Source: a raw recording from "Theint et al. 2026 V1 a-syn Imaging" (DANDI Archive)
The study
Lewy body dementias involve alpha-synuclein aggregates in cortical neurons and impaired visual perception. The authors injected primary visual cortex (V1) of Thy1-jRGECO1a mice with alpha-synuclein pre-formed fibrils, which seed aggregates, or a control solution, and imaged the awake mice through a cranial window over the following months.

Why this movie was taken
It is one of many recordings collected to measure spontaneous and visually evoked activity. Mouse 271, awake and head-fixed, faces a black screen with no visual stimulus, 4 months after injection; the file does not say which injection it received. Upper layers of V1, single plane. jRGECO1a brightens when neurons and their processes fire; it does not report aggregates. Left: fluorescence. Right: dF/F of the same field against each pixel's 30th percentile in this clip, black 0% to white +85%; faint flickering grain is photon noise. Pixels 1.1 µm. 150 frames, 0.4 s apart (4 raw frames averaged, 10 Hz), 0 to 59.6 s, an excerpt of a 3000-frame recording. Frames rigidly aligned and smoothed; motion in depth remains; bleaching uncorrected; view may be rotated or mirrored.

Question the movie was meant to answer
How much spontaneous activity do V1 neurons show without visual stimulation, where and when, for comparison between fibril-injected and control mice?

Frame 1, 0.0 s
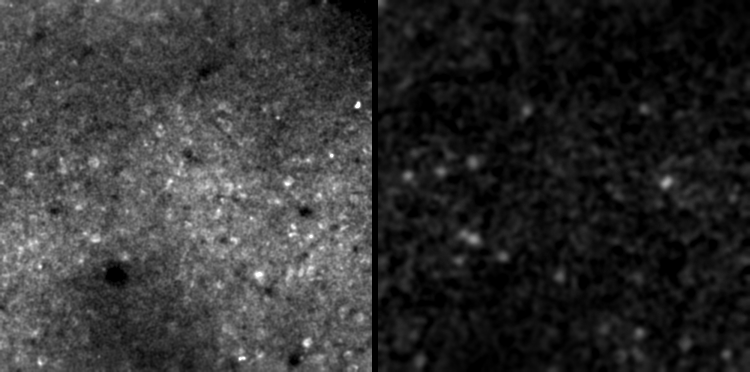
The upper layers of visual cortex are in a sparse, quiet state as the clip opens: around a dozen separate, roughly soma-sized spots stand above baseline in dF/F, while the neuropil between them stays near zero. Thy1 drives jRGECO1a mainly in excitatory pyramidal neurons, whose cell bodies lie in a dense felt of labelled dendrites and axons, seen as the diffuse glow in the fluorescence view. Dark round gaps are probably blood vessels, which lack the indicator.

When a pyramidal cell fires, voltage-gated channels admit calcium, jRGECO1a binds it and brightens, and the signal outlasts the spikes by hundreds of milliseconds. Each spot therefore probably marks a neuron that has just fired, although one frame cannot show whether its calcium is rising or decaying. Several lie close together left of centre, but shared input cannot be inferred yet. Some of the brightest cells in fluorescence show little dF/F, so resting brightness is no guide to firing.

Without a visual stimulus, activity must come from recurrent cortical circuits, thalamic input and arousal or movement signals. The recording asks how much of this persists four months after injection. Seeded alpha-synuclein could alter excitability or synapses, but aggregates are invisible here and this mouse's treatment is unknown.

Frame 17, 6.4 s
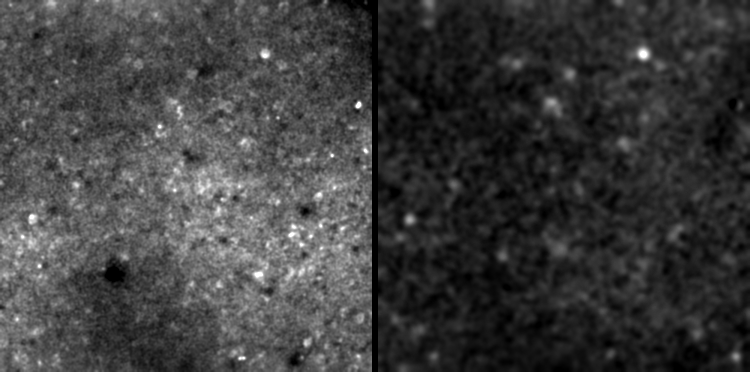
Spontaneous firing keeps passing between individual neurons, while the neuropil around them swings up and down. At 0.4 s a right-hand neuron becomes the strongest in the field, and another fires at the upper edge; both fade within about 0.4 s, as expected of short bursts. The cells active at the start, including the group left of centre, have mostly returned to baseline, though one of them fires again around 2 to 3 s.

Two neurons show contrasting patterns. A cell beside the large vessel is weakly raised from 2.4 s, bursts at 3.2 s, is still bright at 3.6 s and is quiet by 4.0 s. A cell in the upper right is faintly active between 0.8 and 2.4 s, silent by 3.2 s, and then fires unevenly: it peaks at 5.2 s, sinks by 6.0 s and jumps at 6.4 s to become the brightest in the field. It probably fires separate bursts, the last one much stronger.

Neuropil falls at 3.6 to 4.0 s, recovers at 4.4 s, is near zero at 5.2 s and rises field-wide to about 11% by 6.4 s as several cells in the upper field brighten. Vessel gaps and fine bright spots stay as sharp through these swings, so they probably report calcium in dendrites and axons rather than a change of focus.

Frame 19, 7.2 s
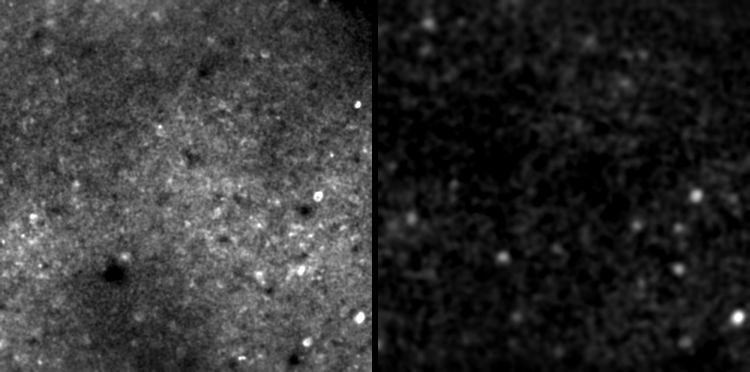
Spontaneous firing moves to a different set of neurons within 0.8 s. The upper-right cell that burst at 6.4 s is already dimmer at 6.8 s and almost at baseline by 7.2 s, so its spiking probably stopped and pumps and exchangers cleared its calcium. In V1 of other Thy1-jRGECO1a mice the somatic signal halves in about 0.11 to 0.18 s after a visual response [PMC6181368], so so quick a loss needs no other cause.

Two cells on the right take over: one near the lower edge jumps up by 6.8 s and stays bright, while another, farther up, becomes strong only at 7.2 s, its bright cytoplasmic ring around a dimmer nucleus confirming a soma. These steps within one frame suggest spike bursts. Near the upper-left edge, a cell peaks at 6.8 s and is already fading. The neuron beside the large vessel brightens again after its 3.2 s event.

Neuropil dF/F falls from about 11% to 5% as these somata fire, so strong local spiking need not accompany widespread input. Fixed landmarks keep their sharpness, and neighbouring cells change in opposite directions, so a focus shift explains little of this.

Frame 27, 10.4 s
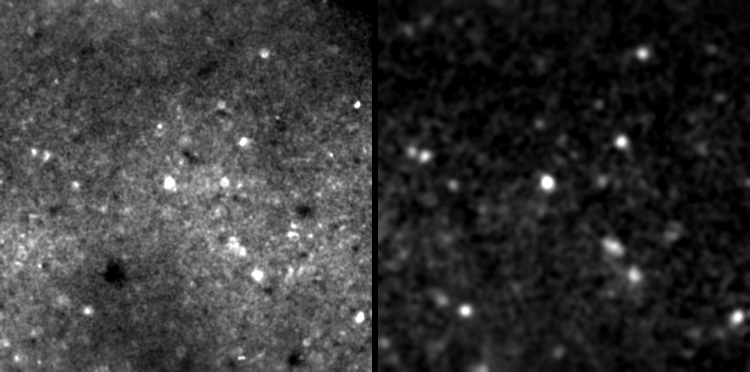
Spontaneous activity thins out and then recruits a new, scattered group of neurons. The lower-right cell that had just fired returns to baseline by 8.0 s, and the right-hand cells weaken. Two upper-left neurons fire next, one from 7.6 to 8.4 s and another nearer the upper edge at 8.4 s; at 8.8 s only weaker somatic signals remain. By 10.4 s about ten somata across the field stand clearly above baseline, but their onsets are staggered: a cell right of centre is bright by 9.2 s, a lower-left neuron and a pair at the left appear by 10.0 s, and an upper neuron and a close pair right of centre brighten strongly only at 10.4 s.

The central neuron is moderately raised from 8.8 s, then climbs from 9.6 s to become one of the brightest, so its spiking probably intensified. The neuron near the lower-right edge fires a second burst, reappearing at full strength at 9.6 s after about 1.6 s of silence.

Neuropil rises only slightly at 10.4 s. Shared recurrent or arousal-related drive may be recruiting these cells, though chance overlap remains possible; stable landmarks argue against a simple focus shift.

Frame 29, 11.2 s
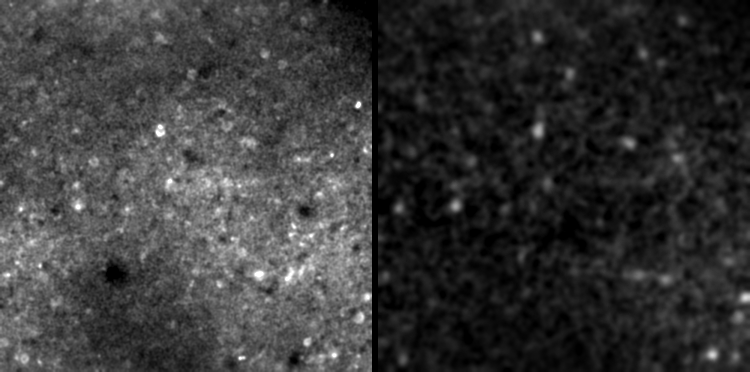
The scattered group of active neurons stops firing within 0.8 s, and a different group takes over. The lower-left cell, the left-hand pair and the close pair right of centre already weaken at 10.8 s. The upper neuron is still strengthening then, yet it and the central neuron each lose about two thirds of their signal 0.4 s later. In V1 of other Thy1-jRGECO1a mice the signal halves in about 0.11 to 0.18 s once a response ends [PMC6181368], so clearance after spiking stops accounts for these losses.

The active cell in the upper right half seems to shift sideways, but it is one of two touching somata: the left one fades as the right one stays up. A neuron left of centre, another above the centre and two near the lower-right edge brighten by 11.2 s, probably through new bursts.

Vessel gaps and fine bright spots stay equally sharp throughout, and neuropil dF/F rises slightly instead of falling, so a change of sampled layer is unlikely to have produced this handover. Firing in this group ends nearly together, as expected if a shared drive or local recurrent excitation lapsed, or if inhibition followed the burst.

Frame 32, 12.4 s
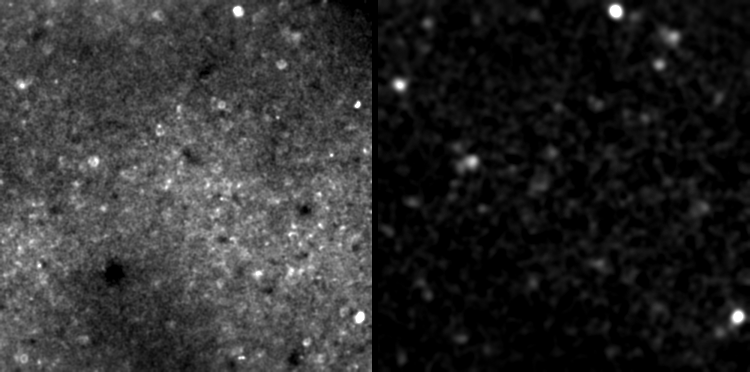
Spontaneous activity narrows to a few strongly firing neurons as the rest of the field goes quiet. A cell near the lower-right edge, moderate at 11.2 s, brightens until it reaches the top of the dF/F range by 12.0 s and stays there, so it is probably spiking repeatedly and accumulating calcium. Its neighbour fires too, bright at 11.6 and 12.0 s, but fades strongly by 12.4 s. The two therefore burst together at first and stop at different times.

A neuron at the upper edge switches on abruptly at 12.0 s and stays at full range. Another near the left edge and one left of centre become strong only at 12.4 s. An upper-right cell peaks at 11.6 s and fades over two frames, as calcium clearance would predict. The cell at the right edge that fired at 11.2 s has lost most of its signal 0.4 s later, again as expected of a short burst.

Neuropil dF/F rises to about 11% at 11.6 s, one of the larger broad rises so far, with many weaker somata raised. It then drops to about 3% while the remaining somata are brightest, so widespread local input seems unnecessary for strong bursts.

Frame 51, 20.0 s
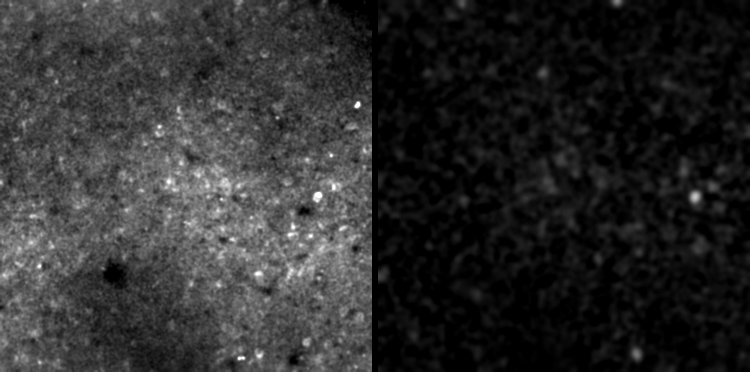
Spontaneous firing sinks into a deep, nearly field-wide lull, broken by one local burst, and then resumes in a few neurons. The lower-right neuron falls silent by 13.2 s but fires a second strong burst at 13.6 to 14.0 s, while the upper-edge neuron stays strongly active over the same period and another near the left edge fires. By 14.8 s these strong signals are gone.

From 14.8 to 18.0 s most of the field is quiet, and neuropil dF/F reaches zero at 16.4 to 17.2 s. In the middle of that silence two touching neurons in the lower-right corner fire together, strongest at 16.8 s. A local cluster can therefore burst while the surrounding network is quiet. Fine bright structures stay in place and equally sharp, so recurrent or arousal-related drive has probably weakened.

By 18.4 s central neurons fire again, one of them strongly. At 18.8 to 19.2 s the neuron beside the large vessel, active earlier, becomes the strongest, alongside weaker central cells. By 20.0 s it is quiet, and a right-hand neuron has become the strongest, so activity returns cell by cell rather than as a synchronized burst.

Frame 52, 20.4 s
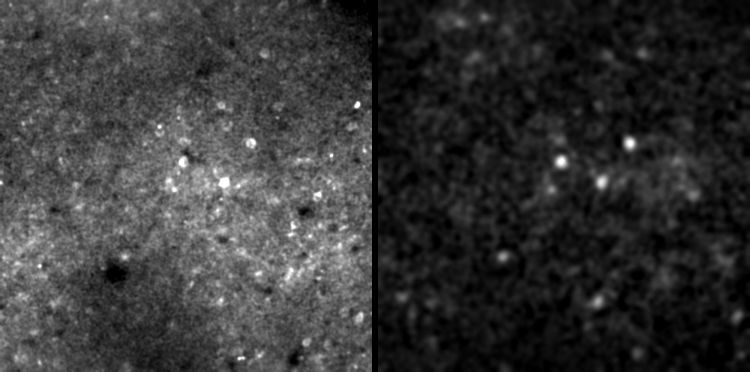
Spontaneous activity now recruits several neurons almost together. Three somata around the centre, near baseline at 20.0 s, become the strongest signals within 0.4 s, while the neuron beside the large vessel and one in the lower field also rise. Spike bursts probably drive these steps. Two of the three had already fired between 18.4 and 19.6 s, at different moments, so what is new is their coincidence.

Neuropil dF/F also rises, from about 3% to 7%, most clearly in a diffuse patch right of centre, as expected if local dendrites and axons share in the activity. Recurrent or arousal-related input could do this, although 0.4 s samples cannot show whether one cell leads the others.

The right-hand neuron that led at 20.0 s falls by about a third in the same interval, which partial calcium clearance accounts for. Vessel gaps and fine bright spots are unchanged between the two moments, so the synchrony is probably genuine firing and not tissue moving into focus.

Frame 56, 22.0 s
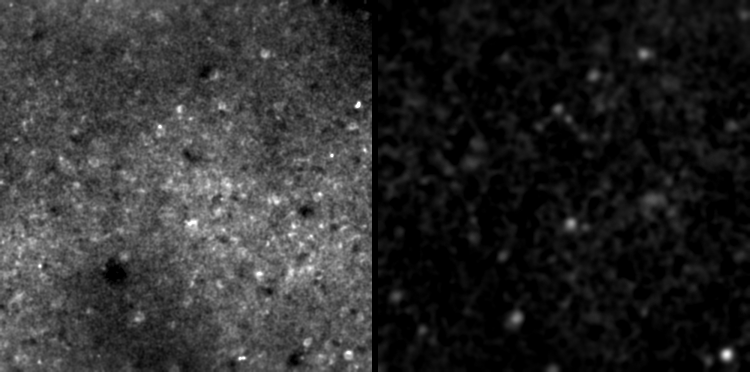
The near-synchronous burst in the central neurons is brief, and spontaneous activity then passes to other cells. All three central somata dim in place by 20.8 s and are close to baseline at 21.2 s, as calcium clearance after a short shared burst predicts. Another neuron to their right peaks at 20.8 s, and a neuron near the lower-left edge is bright at 20.8 and 21.2 s, so recruitment does not stop at once.

At 21.6 s the neuron beside the large vessel fires again, much more strongly than at 20.4 s, together with a lower-right neuron and weaker upper cells. The lower-right cell remains bright at 22.0 s, suggesting continued spiking.

The neuron beside the vessel, however, loses about three quarters of its signal within 0.4 s. That suits a short burst in this indicator, which halves in under 0.2 s in V1 of other Thy1-jRGECO1a mice [PMC6181368]. Neuropil dF/F falls to about 3% over the same step while a central and a lower neuron brighten, so shared drive probably wanes as individual cells continue to fire. Vessel outlines and fine bright spots stay as they were.

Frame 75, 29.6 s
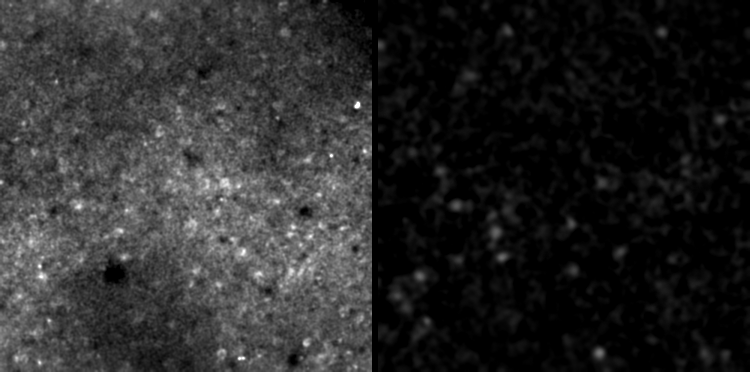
Spontaneous activity runs through a series of strong bursts in single neurons, separated by a deep lull. The upper-central neuron, modestly active at 22.0 s, holds the top of its range from 22.4 to 23.2 s. The neuron beside the large vessel bursts again at 22.8 s, and a left-hand and a central neuron join by 23.2 s. The upper-central cell has sunk by 24.0 s but rises once more at 24.4 s before going silent, so it probably fires a second, weaker burst.

At 24.4 s neuropil dF/F rises across most of the field while only a lower neuron is strong. Distributed input to dendrites, or activity in axons, could produce this without recruiting many somata. At 26.4 s another modest neuropil rise accompanies a neuron below the centre firing at full range, with weaker cells. By 27.2 s both neuropil and somata are nearly silent together, which suggests that shared drive has weakened.

Neurons clustered in the lower-right corner take turns or overlap: one peaks at 25.2 s, and its neighbour is active at 25.6 to 26.4 s and again at 28.4 to 28.8 s. A central neuron fires at 29.2 s. By 29.6 s activity is scattered and weak, with no strong burst.

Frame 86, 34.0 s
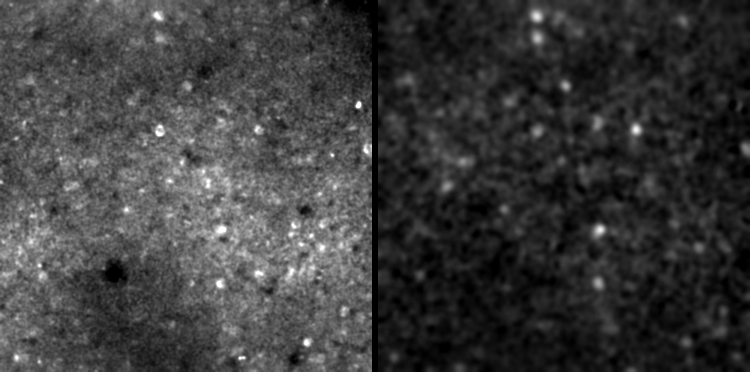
Spontaneous activity falls into another deep lull, then rebounds widely. Two neurons, one in the upper left and one near the centre, fire strongly at 30.4 s but are back near baseline by 31.2 s, as expected of short bursts. By 32.0 s somata and neuropil are almost silent together, about as quiet as at 27.2 s, suggesting that shared drive has weakened.

Recovery starts in somata. After a few weak signals at 32.4 s, a neuron at the upper edge is very bright from 32.8 s, joined by 33.2 s by a right-edge cell and a loose group left of centre, while neuropil remains low. Neuropil begins to rise at 33.6 s. By 34.0 s those cells are dimmer, several other neurons have brightened, and neuropil dF/F is raised across nearly the whole field, to about 10%.

Such a broad rise fits distributed input to dendrites and axons. Neuropil in other awake mouse V1 recordings is coherent over at least 200 µm, while single cells share much less of that signal [PMC5519560]. Its source is open: in darkness, running had little overall effect on V1 pyramidal cells [PMC5946730], so movement is not an obvious driver.

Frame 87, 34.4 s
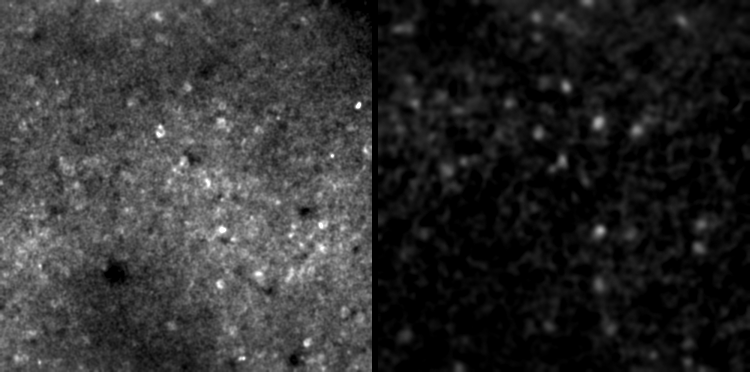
The broad activation at 34.0 s is short-lived: neuropil dF/F falls from about 10% to 3% of baseline within 0.4 s, while several somata remain clearly active. If shared input drove the rise, it has probably ended, leaving calcium in the cells that spiked most. A drop this fast is within the indicator's reach, since jRGECO1a signals in V1 of Thy1 mice halve in under 0.2 s [PMC6181368]. Vessel gaps and fine bright spots keep their sharpness, which makes movement in depth an unlikely main cause and leaves distributed input as the better reading.

Somata do not all follow the neuropil. The two upper neurons lose most of their signal and a cell right of centre dims, but its left-hand neighbour brightens into a clear ring, as a soma does when its cytoplasmic indicator binds calcium. The neuron below the centre fades only slightly, suggesting that it keeps spiking. Two adjacent cells at the lower right and a small pair near the centre also rise, probably as newly firing neurons. The fall of shared activity and the firing of individual cells are thus partly independent.

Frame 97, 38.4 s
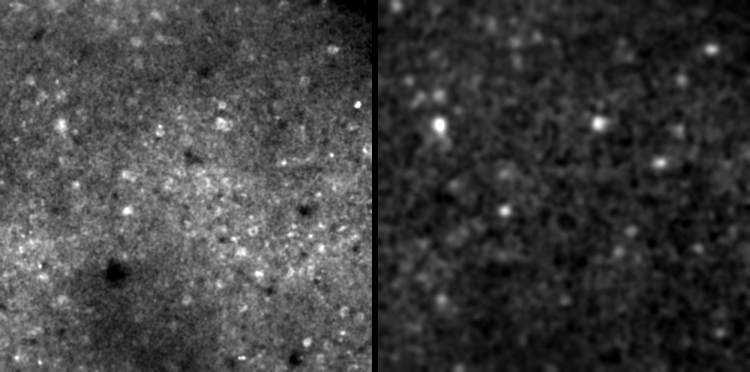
Spontaneous activity moves through a few separate bursts, falls almost silent, then returns across the field. Most somata active at 34.4 s have faded by 35.2 s, when a lower-right neuron fires; by 35.6 s its neighbour leads instead, with cells at the upper and right edges. Neuropil dF/F rises then only in the lower-right part, perhaps reflecting local input. An upper-left neuron goes from faint at 35.6 s to the strongest signal at 36.4 s, probably through added spiking.

From 36.8 to 37.6 s somata and neuropil are at or below baseline everywhere, the deepest quiet so far. Mean fluorescence is 11% below its resting level at 37.2 s, almost evenly across the field, yet small bright spots that do not respond to firing keep their full brightness above background. The neuropil has therefore probably lost calcium, as expected if shared drive to this whole patch of cortex lapsed.

Recovery is abrupt. Neuropil and several somata, including a lower-right neuron, are up by 38.0 s. At 38.4 s neuropil reaches about 12% field-wide and five somata stand out, including the upper-central cell active at 34.4 s and a different upper-left neuron. This second lull and rebound fits fluctuating arousal or recurrent drive.

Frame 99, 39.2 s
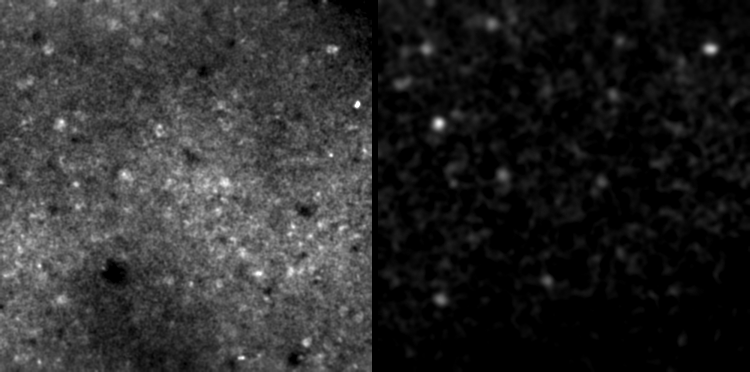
The field-wide rebound subsides again within 0.8 s, leaving two neurons strongly active. Neuropil dF/F falls from about 12% to 8% at 38.8 s and 2% by 39.2 s, most completely in the lower half. Shared input has probably waned. The vessel gaps and fine bright spots are the same before and after, while the processes and somatic rings that dim are calcium-dependent signal, so the drop does not require tissue movement. A second rise and fall of the same kind strengthens the case for a fluctuating drive to this patch of cortex.

Individual cells diverge as the neuropil falls. By 38.8 s the upper-central and left-of-centre neurons lose nearly all their signal, while a neuron left of the large vessel jumps from faint to bright and a left-edge pair and an upper cell brighten. These newcomers dim by 39.2 s, probably after brief bursts. The upper-left and upper-right neurons stay bright throughout; at this indicator's speed that implies continued spiking rather than slow clearance.

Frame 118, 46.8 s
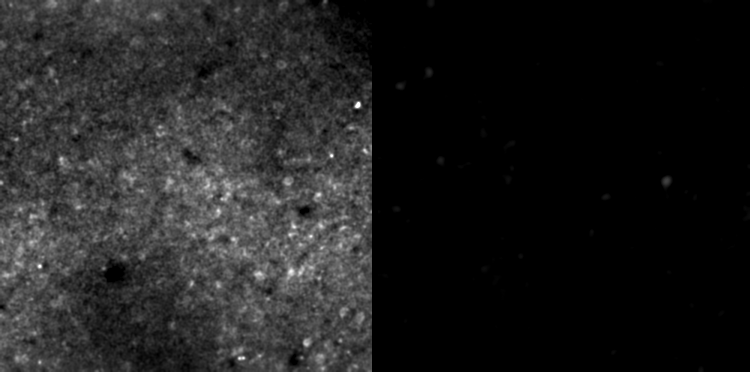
Spontaneous activity makes one more broad swing, from near silence through scattered bursts to a second deep quiet. The two neurons still bright at 39.2 s are lost by 40.4 s, after a right-hand neuron has fired at 39.6 s. Near silence lasts to 41.2 s. Neuropil dF/F then rises modestly at 41.6 s while several left-half somata brighten, and stays raised to 44.8 s, which could reflect renewed recurrent or arousal-related input.

Within this period the active cells differ. A neuron at the lower-right edge is at or near full range from 42.8 to 44.0 s and fades after 44.4 s, so it probably spikes repeatedly for over a second; its small return at 45.6 s suggests a further, weaker event. One left of centre stays moderately raised from 41.6 to 45.2 s, suggesting steady low-rate spiking.

Neuropil falls first, by 45.6 s, while two central somata are active. From 46.0 to 46.8 s almost the whole field is at or below baseline, about as deeply as at 37.2 s, with only a right-hand neuron faintly raised at the end. The lower-right neuron remains visible as a dim ring, so its calcium probably did fall. Unchanged landmarks point to a real loss of activity.

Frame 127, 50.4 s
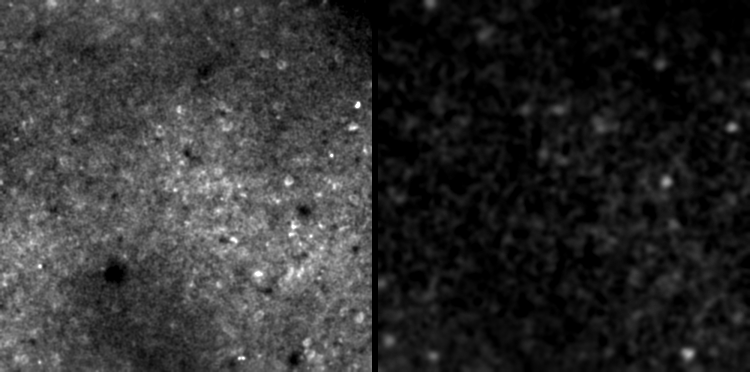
Spontaneous activity recovers from the near-silence, first diffusely and weakly, then through a few separate bursts. By 47.6 to 48.0 s neuropil dF/F is modestly raised across the field, together with an adjacent pair of upper-right cells and a lower-right neuron. One cell of the pair is strongest at 48.4 s and still bright at 48.8 s while its neighbour dims, and a lower-left corner neuron becomes the brightest at 48.8 s. Both bright cells fade sharply by 49.2 s. The upper-right cell remains as a dim somatic ring in place, so a brief spike burst followed by calcium clearance fits better than its loss from focus.

Neuropil then stays raised mainly in the right half at 49.2 to 49.6 s while the left falls near zero, before spreading across most of the field by 50.4 s. Regional input to dendrites and axons could do this, since fixed structures on both sides stay equally sharp. At 50.0 s a neuron at the right edge of the field fires the strongest burst of this recovery.

The lower-right neuron, active at 48.0 s, and the right-hand neuron left faintly raised at 46.8 s both reappear at 50.4 s after dropping out, suggesting separate bursts in the same cells.

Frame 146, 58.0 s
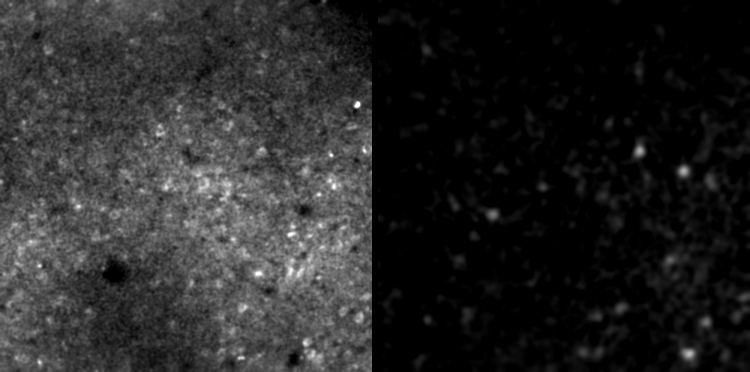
Spontaneous activity fades from a broad rise into separate bursts, with a different set of neurons leading at each sampled moment. At 51.6 s neuropil dF/F is raised nearly field-wide, most in the lower half, with several moderately active somata. A left-edge neuron fires strongly at 52.0 to 52.4 s. By 52.8 s neuropil has dropped in the upper right, yet strong signals appear in an upper-right neuron, a central one and cells along the left, of which the lower-left corner neuron peaks at 53.2 s.

Beside the large vessel, the farther of two neighbours leads at 52.8 s, with the nearer weakly raised; the nearer then fires alone at 54.4 s. The upper-right neuron does not simply fade: it is near baseline at 53.6 to 54.0 s, fires more strongly at 54.8 s and is quiet by 55.6 s, so it produces two separate bursts. A lower-right neuron builds up from 55.6 to 56.4 s. The right-hand and lower-right-corner neurons active at 50.4 s return at 55.6 and 58.0 s respectively, again suggesting separate bursts.

Raised neuropil lies mostly in the upper field at 56.8 s but at the lower right by 58.0 s. Such shifting patches fit regional input, because landmarks stay sharp across the field.

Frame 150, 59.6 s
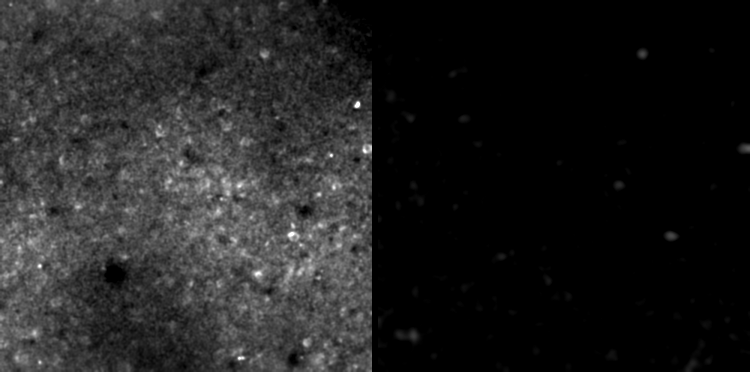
Spontaneous activity ends the clip with one more cycle of quiet, broad activation and collapse. The cells active at 58.0 s have mostly faded by 58.4 s. At 58.8 s neuropil dF/F rises slightly across the field, much less than at 34.0 or 38.4 s, as the neuron beside the large vessel and one near the lower-left corner brighten abruptly, with two upper cells weaker, probably through near-synchronous bursts. By 59.2 s the vessel neuron dims in place and one upper cell is lost, while an upper-right and a right-hand neuron brighten. The lower-left neuron stays bright, suggesting continued spiking, and the glow around it may be its own dendrites or out-of-focus light.

By 59.6 s neuropil falls below baseline and the strong somata keep only about a quarter or less of their signal. Published kinetics for Thy1-jRGECO1a allow such a fall in 0.4 s once spiking stops [PMC6181368], and fixed landmarks stay sharp, so firing probably ended almost together.

Over this minute, strong bursts stayed sparse and staggered, with many recurring in the same cells, on top of field-wide swings that probably reflect neuropil calcium. Nothing here reveals the treatment.

